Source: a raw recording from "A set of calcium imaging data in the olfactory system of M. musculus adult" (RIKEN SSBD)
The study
Two-photon GCaMP calcium imaging in living adult mice, at several stages of the olfactory system, comparing activity during nasal airflow (natural breathing, artificial sniffing or continuous flow) and during odors at several dilutions.

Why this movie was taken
It is one of a series pairing benzaldehyde or valeraldehyde (both 1:100) with periodic or continuous airflow. This one is benzaldehyde with periodic airflow, one artificial sniff per 0.6 s; odor, dilution and airflow are inferred from file labels (the sniff period also from the series' signals). The target is mitral/tufted cells, probably their dendrites in glomeruli (inferred); GCaMP variant not recorded. Both panels show the same 509 x 24 µm strip, 0.66 µm per pixel (enlarged 3x). Top: gray fluorescence, lightly smoothed. Bottom: dF/F against the mean of 47-52 s, 4 µm blur: black no change, red +30%, yellow +80%, white +150% or more, blue -25%, cyan -50%. The 207 frames, 0.106 s apart, each average 3 scans and cover 47.0-68.8 s of a 76 s recording. Stimulus times are not recorded; odor onset at about 54 s is inferred from sampled trials. No motion or bleaching correction; detector offset not subtracted.

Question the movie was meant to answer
Does the calcium signal along the strip change with sniffing or odor, and if so where, when and in which direction?

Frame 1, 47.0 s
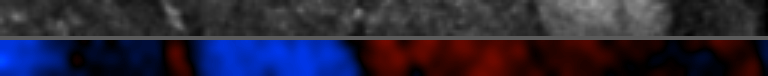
The strip probably crosses the glomerular layer of the olfactory bulb, where axons of sensory neurons sharing one odorant receptor converge on a glomerulus and release glutamate onto the apical tufts of its mitral and tufted cells. Depolarisation and spiking there let calcium in and brighten GCaMP, while periglomerular and short-axon cells feed back inhibition. Sensory neurons can respond to airflow pressure as well as odorants, to a degree that differs between receptor types; in other work about half of glomeruli respond to airflow alone (PMC13116878). Each artificial sniff can therefore drive some glomeruli in clean air. The experiment asks how benzaldehyde changes that rhythm.

Odor has presumably not yet arrived, but the tufts are already unequally active. One stretch roughly 105 µm long, about the width of a glomerulus, sits about 20% below its own pre-odor mean, as does the tissue at one end, while the adjoining stretch lies about 10% above its mean. The abrupt border between them suggests separate glomerular units, probably caught at different phases of the sniff cycle; a single frame cannot exclude slower spontaneous fluctuation. Farther along, a compact domain about 85 µm wide has the brightest GCaMP, yet is near its mean, so its brightness may reflect denser expression or higher resting calcium rather than a response. A thin bright process near the low stretch is probably a dendrite.

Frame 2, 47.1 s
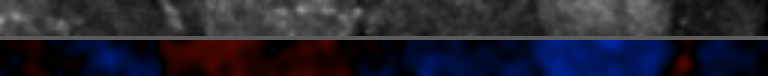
The tufts in the low stretch take up calcium together within about 0.1 s: GCaMP there climbs from about 20% below its mean to about 5% above it, and small bright spots, probably dendritic branches, stand out. Such a quick, shared rise suits a synchronous volley of sensory input with mitral/tufted spiking, probably driven by airflow, since odor is not expected yet. It also argues against purely slow spontaneous drift. The tissue at the near end rises with it, from nearly 20% below its mean to about its mean.

The adjoining stretch moves the other way, from about 10% above its mean to slightly below, and the bright compact domain also dims by roughly an eighth, so it is active too. This fits neighbouring glomeruli being out of phase, one activated while others clear calcium after their own peak or are inhibited. A loss of this size in 0.1 s is within reach of a fast GCaMP. Slight axial brain movement could contribute, although the thin process stays in place. Whether this repeats every 0.6 s remains to be seen.

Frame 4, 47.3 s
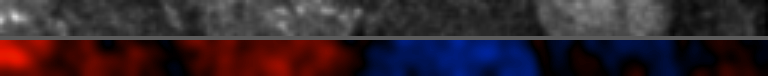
The glomeruli are moving through their calcium cycles at staggered times. The tufts in the low stretch peak about 20% above their mean near 47.2 s and have halved that excess by 47.3 s. The near end rises almost in step with them, also reaching nearly 20%, but holds that level to 47.3 s while its brightest spots, probably dendrites, approach 30%; the weak stretch between them follows, to about 8%. Rising from trough to peak in about 0.2 s would fit a 0.6 s sniff drive, though one cycle is still incomplete.

The adjoining stretch sinks to about 10% below its mean, probably calcium clearance, inhibition or both. The compact domain instead bottoms about 13% below near 47.2 s and is almost back at its mean 0.1 s later, perhaps beginning its own sniff-driven rise. Different sensory input latencies and local inhibition could produce such lags. The thin process fades slightly without moving, so a small focal shift is possible, but a single brief shift would not readily explain the staggered timing.

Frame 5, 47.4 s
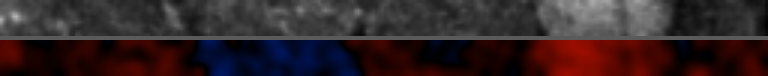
The strip's calcium rhythm has nearly swapped sides. The compact domain's tufts brighten together from near their mean to about 14% above it, probably as sniff-driven input depolarises them, supporting the earlier suggestion that their own rise was starting. The adjoining stretch also recovers, from about 10% below its mean to slightly above it, so its trough was at 47.2-47.3 s.

The formerly low stretch drops from about 11% above its mean to about 5% below it, and the near end also dims but stays slightly above its mean. In the former, the return below the mean about 0.3 s after its rise roughly matches half of a 0.6 s sniff cycle, though repetition is still needed. Staggered input latency, perhaps sharpened by inhibition between glomeruli, could explain the opposing phases. The low stretch loses about a seventh of its signal in 0.1 s, which calcium clearance could produce with a fast GCaMP, so the speed alone does not call for motion; breathing-linked axial movement is still not excluded.

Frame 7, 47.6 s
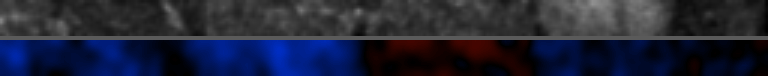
The glomeruli have now completed roughly one calcium cycle. The 47.6 s pattern resembles that of 0.6 s earlier, slightly further along: the formerly low stretch and near end are again about 10% below their means and the adjoining stretch slightly above. This first return at the artificial-sniff period supports airflow-driven mitral/tufted activity before the inferred odor onset, although one repeat is not yet a rhythm.

The glomeruli turn in sequence. The tufts of the low stretch bottom near 47.5 s, about 20% below their mean, then begin to recover, perhaps ahead of the next sensory volley. The adjoining stretch peaks at that same moment, about 12% above its mean. The compact domain, already high at 47.4 s, falls slightly below its mean by 47.6 s, probably as input wanes and calcium is cleared. Different input latencies, with or without lateral inhibition, could produce this order. Periodicity alone does not exclude motion, since airflow- or breathing-linked displacement could also recur.

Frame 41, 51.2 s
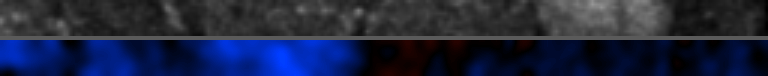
The glomeruli hold an airflow-linked rhythm before the inferred odor onset. About six sniff periods on, each one still has its own timing. The tufts of the low stretch go from a trough at 50.6 s, about 20% below their mean, to a peak near 14% above it at 50.8 s, then return to the trough by 51.1 s. The near end keeps time with them, the compact domain peaks near 51.0 s and the adjoining stretch near 51.1 s, the same order as before. This return of the cycle strengthens the case for a rhythm locked to the artificial sniff, with phase probably set by each glomerulus's sensory input latency and local inhibition. In companion movies of this strip under continuous airflow, no such pre-odor rhythm appears.

The low stretch rises somewhat faster than it falls, as expected of calcium entry followed by clearance. Domain borders move sideways by less than about 0.1 µm with the sniff, so lateral motion is not the source; a small axial contribution remains possible. The low stretch's peaks ease from about 22% to 14-17% over these sniffs while its troughs hold, perhaps mild adaptation to the airflow; the compact domain is steady. This is a usable baseline for benzaldehyde.

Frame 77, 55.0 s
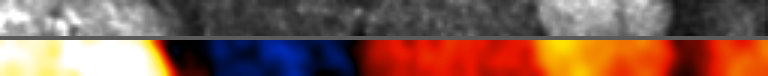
Benzaldehyde has probably now reached the receptors and recruited several glomeruli. The airflow rhythm is regular until 54.6 s. The low stretch's next pulse comes about 0.2 s early, at 54.8 s, and is small, perhaps because the air pulse was re-timed when the odor was switched in. At that moment the weak stretch jumps to roughly 80% above its mean, leading the near end at about 30%. By 55.0 s the near end reaches about 135% and most of the weak stretch 150% or more, consistent with strong sensory input and mitral/tufted spiking. The sharp oblique border shows that the weak stretch, which the early notes barely credited, probably holds its own glomerulus.

The adjoining stretch follows, reaching nearly 40% at 54.9 s and already falling by 55.0 s. The compact domain climbs to about 55% by 55.0 s, and the far end to about 35%, so odor input still arrives with staggered latency. The low stretch is not excited: it peaks only about 5% above its mean at 54.8 s, then falls to about 8% below. Its receptors may respond weakly to benzaldehyde, or neighbours may inhibit it; one sniff cannot separate these. Rises this large and selective make motion an unlikely main cause.

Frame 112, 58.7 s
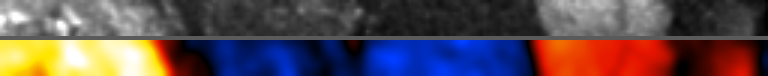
Benzaldehyde drive has settled into different states in neighbouring glomeruli, all presumably fed by the same airflow. The adjoining stretch reverses quickly: its tufts fall back to their mean by 55.3 s and to 20% below it by 55.9 s, then stay about 14-22% below with a rhythm less than a third of its clean-air size. That is clearly deeper than its clean-air trough of about 10% below, so it has lost not only the sniff-driven rise but also calcium that persisted between sniffs. Delayed inhibition through periglomerular and short-axon cells, recruited by active neighbours, is a good candidate, but adaptation or conduction failure in its own sensory axons could also silence it.

The low stretch keeps cycling but is damped: its peaks are only about 5% above its mean until 57 s, then recover to about 10%, with troughs still 23-24% below. Any inhibition is therefore uneven across the strip. The near end and weak stretch remain strongly driven but pulsed, now peaking about 0.1 s after the low stretch, whereas in clean air the near end peaked with it. They fall at 58.3 s and recover within 0.3 s to about 100% and 140%. The compact domain swings between about its mean and 40% above it, less than its early response, suggesting partial adaptation.

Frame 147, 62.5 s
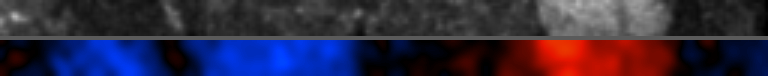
Benzaldehyde excitation fades sniff by sniff and then collapses, probably because the odor has ended or cleared, though the offset time is not recorded. The near end's peaks ease from about 100% to 88% above its mean by 60.5 s, suggesting adaptation; then the weak stretch falls from about 120% to near its mean by 61.0 s. It stays about 10-20% below with little rhythm, and the near end swings from about its mean to nearly 20% below. This undershoot in the most strongly driven tufts suggests lingering inhibition, adapted sensory neurons or mitral/tufted afterhyperpolarisation.

The low stretch nearly misses the next pulse: expected near 61.0 s, it stays about 20% below its mean, then sinks to 32% below at 61.4 s before pulsing again at 61.6 s. The compact domain and adjoining stretch pulse through that cycle, so the airflow probably continued and the low stretch was selectively held down, perhaps by inhibition outlasting the odor. By 62.2 s it reaches about 10% above its mean again.

The adjoining stretch's rhythm is already returning from about 59.4 s; it swings from about 20% below its mean at 62.2 s to around it by 62.5 s. The compact domain again dips about 15% below its mean, peaking near 25% above, so its odor-raised floor is gone. It peaks 0.2-0.3 s after the low stretch, so the clean-air order has survived.

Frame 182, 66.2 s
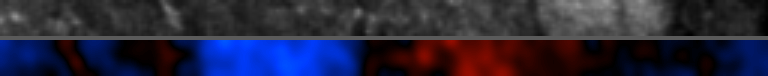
The glomeruli have largely regained their clean-air rhythm, so the changes during benzaldehyde look like reversible reweighting of the sniff drive. The adjoining stretch is fully released: its tufts swing from about 16% below their mean at 65.8 s to 13% above at 66.0 s. Recovery within seconds fits the decay of inhibition or of sensory adaptation and rules out lasting damage, but cannot separate the two.

The weak stretch leaves its undershoot abruptly: about 10-15% below its mean until 64.2 s, it is around its mean from 64.4 s, a step of about 10% confined to this stretch. Such a shared switch looks more like a change of activity state in its tufts than gradual clearance, though the trigger is not visible. The near end remains slightly below its mean with a rhythm about a third of its former size, perhaps from residual adaptation; in other work, habituation after a longer odor was mainly peripheral (PMC4585128). The compact domain still pulses strongly, but from about 25% below its mean to only about 10% above; its higher peaks at 62.5 s were probably residual odor drive. Its lower range now may reflect lingering adaptation, with some bleaching possible. The low stretch regains peaks of 20-24% and still peaks almost 0.3 s ahead of these neighbours, suggesting that latency differences between glomeruli are stable. Small sniff-linked axial motion may still add to these modest swings.

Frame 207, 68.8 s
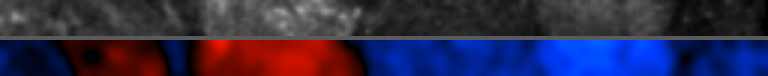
The glomeruli finish close to their pre-odor, airflow-driven mode. The weak stretch overshoots rather than simply returning: at 66.4 s its tufts step from around their mean to about 13% above it, then average some 7% above with a small sniff rhythm, peaking again near 13% at 68.2 s, dipping to their mean at 68.6 s and rising by 68.8 s. Its undershoot was therefore temporary. The near end stays up to about 13% below its mean with about a third of its clean-air rhythm, perhaps still adapted.

The low stretch peaks just over 20% above its mean at 68.2 s and again at about 20% at 68.8 s, one sniff period apart. The compact domain and adjoining stretch peak together between these, about 10% above, and the compact domain then falls to about 25% below. The low stretch's peaks are larger than those just before the odor, which makes general bleaching unlikely.

Benzaldehyde therefore excited some glomeruli, suppressed one and damped another, without abolishing the sniff-locked sequence. Axial motion alone poorly explains the adjoining stretch's rhythm, which was nearly lost during odor while its neighbour kept cycling, then returned. Inhibition and sensory adaptation remain unseparated.

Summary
In the olfactory bulb, sensory axons excite mitral/tufted tufts within glomeruli, and local interneurons inhibit them. GCaMP here reports the resulting calcium, probably in tuft dendrites. In presumed clean air (47.0-54.7 s), several glomeruli pulsed every 0.6 s, the artificial-sniff period, in a fixed sequence: the low stretch and near end first, the compact domain and adjoining stretch 0.2-0.3 s later. Input latency, with or without inhibition, could set this order.

At 54.8 s, presumably as benzaldehyde arrived, the weak stretch jumped and the near end followed, reaching 150% or more and about 135% above their means. The compact domain rose less. The adjoining stretch was excited for about 0.3 s, then held 14-22% below its mean, deeper than its clean-air trough. The low stretch kept cycling with smaller peaks. The near end and weak stretch gave ten sniff-spaced pulses before excitation collapsed near 60.9 s. The low stretch then nearly missed one pulse and sank to 32% below its mean, while the compact domain kept pulsing. The weak stretch undershot until a sudden return at 64.4 s. By 68.8 s most glomeruli pulsed as before, but the near end remained slightly low.

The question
Yes for both sniffing and odor, though the movie answers only partly because stimulus times are inferred. The sniff-period signal swings both ways: the low stretch is about 20% below its mean at 47.0 and 51.2 s, while the compact domain is 14% above at 47.4 s; at 68.8 s they are reversed. In two companion movies of this strip under continuous airflow, this pre-odor rhythm is absent, and borders here move less than 0.1 µm with the sniff, so airflow-driven activity is the better explanation than motion. The probable odor response, about 54.8-60.9 s, is a large increase in the near end and weak stretch (55.0 s, kymograph), a smaller one in the compact domain and far end, a rise then a fall in the adjoining stretch (58.7 s), and damped peaks in the low stretch. A repeat benzaldehyde trial shows the same pattern, but with weaker suppression of the adjoining stretch. The display clips at 150%, and without offset subtraction percentages are not comparable between glomeruli.

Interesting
1. The weak stretch has only a faint rhythm in clean air, yet gives the strongest odor response; the low stretch does the opposite. Yet in a continuous-airflow benzaldehyde movie the low stretch is excited by nearly 90% and the adjoining stretch by about 65%, so neither is simply blind to the odor. Pulsed airflow, or the inhibition and adaptation it brings, may mask their odor input. Fairly sure of the pattern, unsure of the cause, with one such movie. Test: image sensory axon terminals across airflow patterns and odor dilutions.

2. The adjoining stretch nearly loses its sniff rhythm during odor and falls below its clean-air trough; with valeraldehyde under periodic airflow it is the low stretch that is silenced instead. Interneurons driven by active neighbours could veto airflow input: imaging and modelling of mitral/tufted glomeruli elsewhere link greater excitation to suppression of others (PMC11908152), though strong lateral inhibition comes from few glomeruli (PMC6367436). Its own axons could instead adapt. Confident of the loss; the mechanism is a guess. Test: record axon input and tuft output together while blocking GABA receptors.

3. After odor the low stretch nearly skips one pulse, which the repeat trial also shows, and the weak stretch undershoots for about 3.4 s, then recovers in one step. The driven glomeruli's peaks and troughs both fall during odor, as adaptation would predict; inhibition outlasting the odor could hold the low stretch down. Sure of the events, unsure of the cause. Test: vary odor duration with sniff and valve times recorded, and see whether the undershoot and the missed pulse scale.

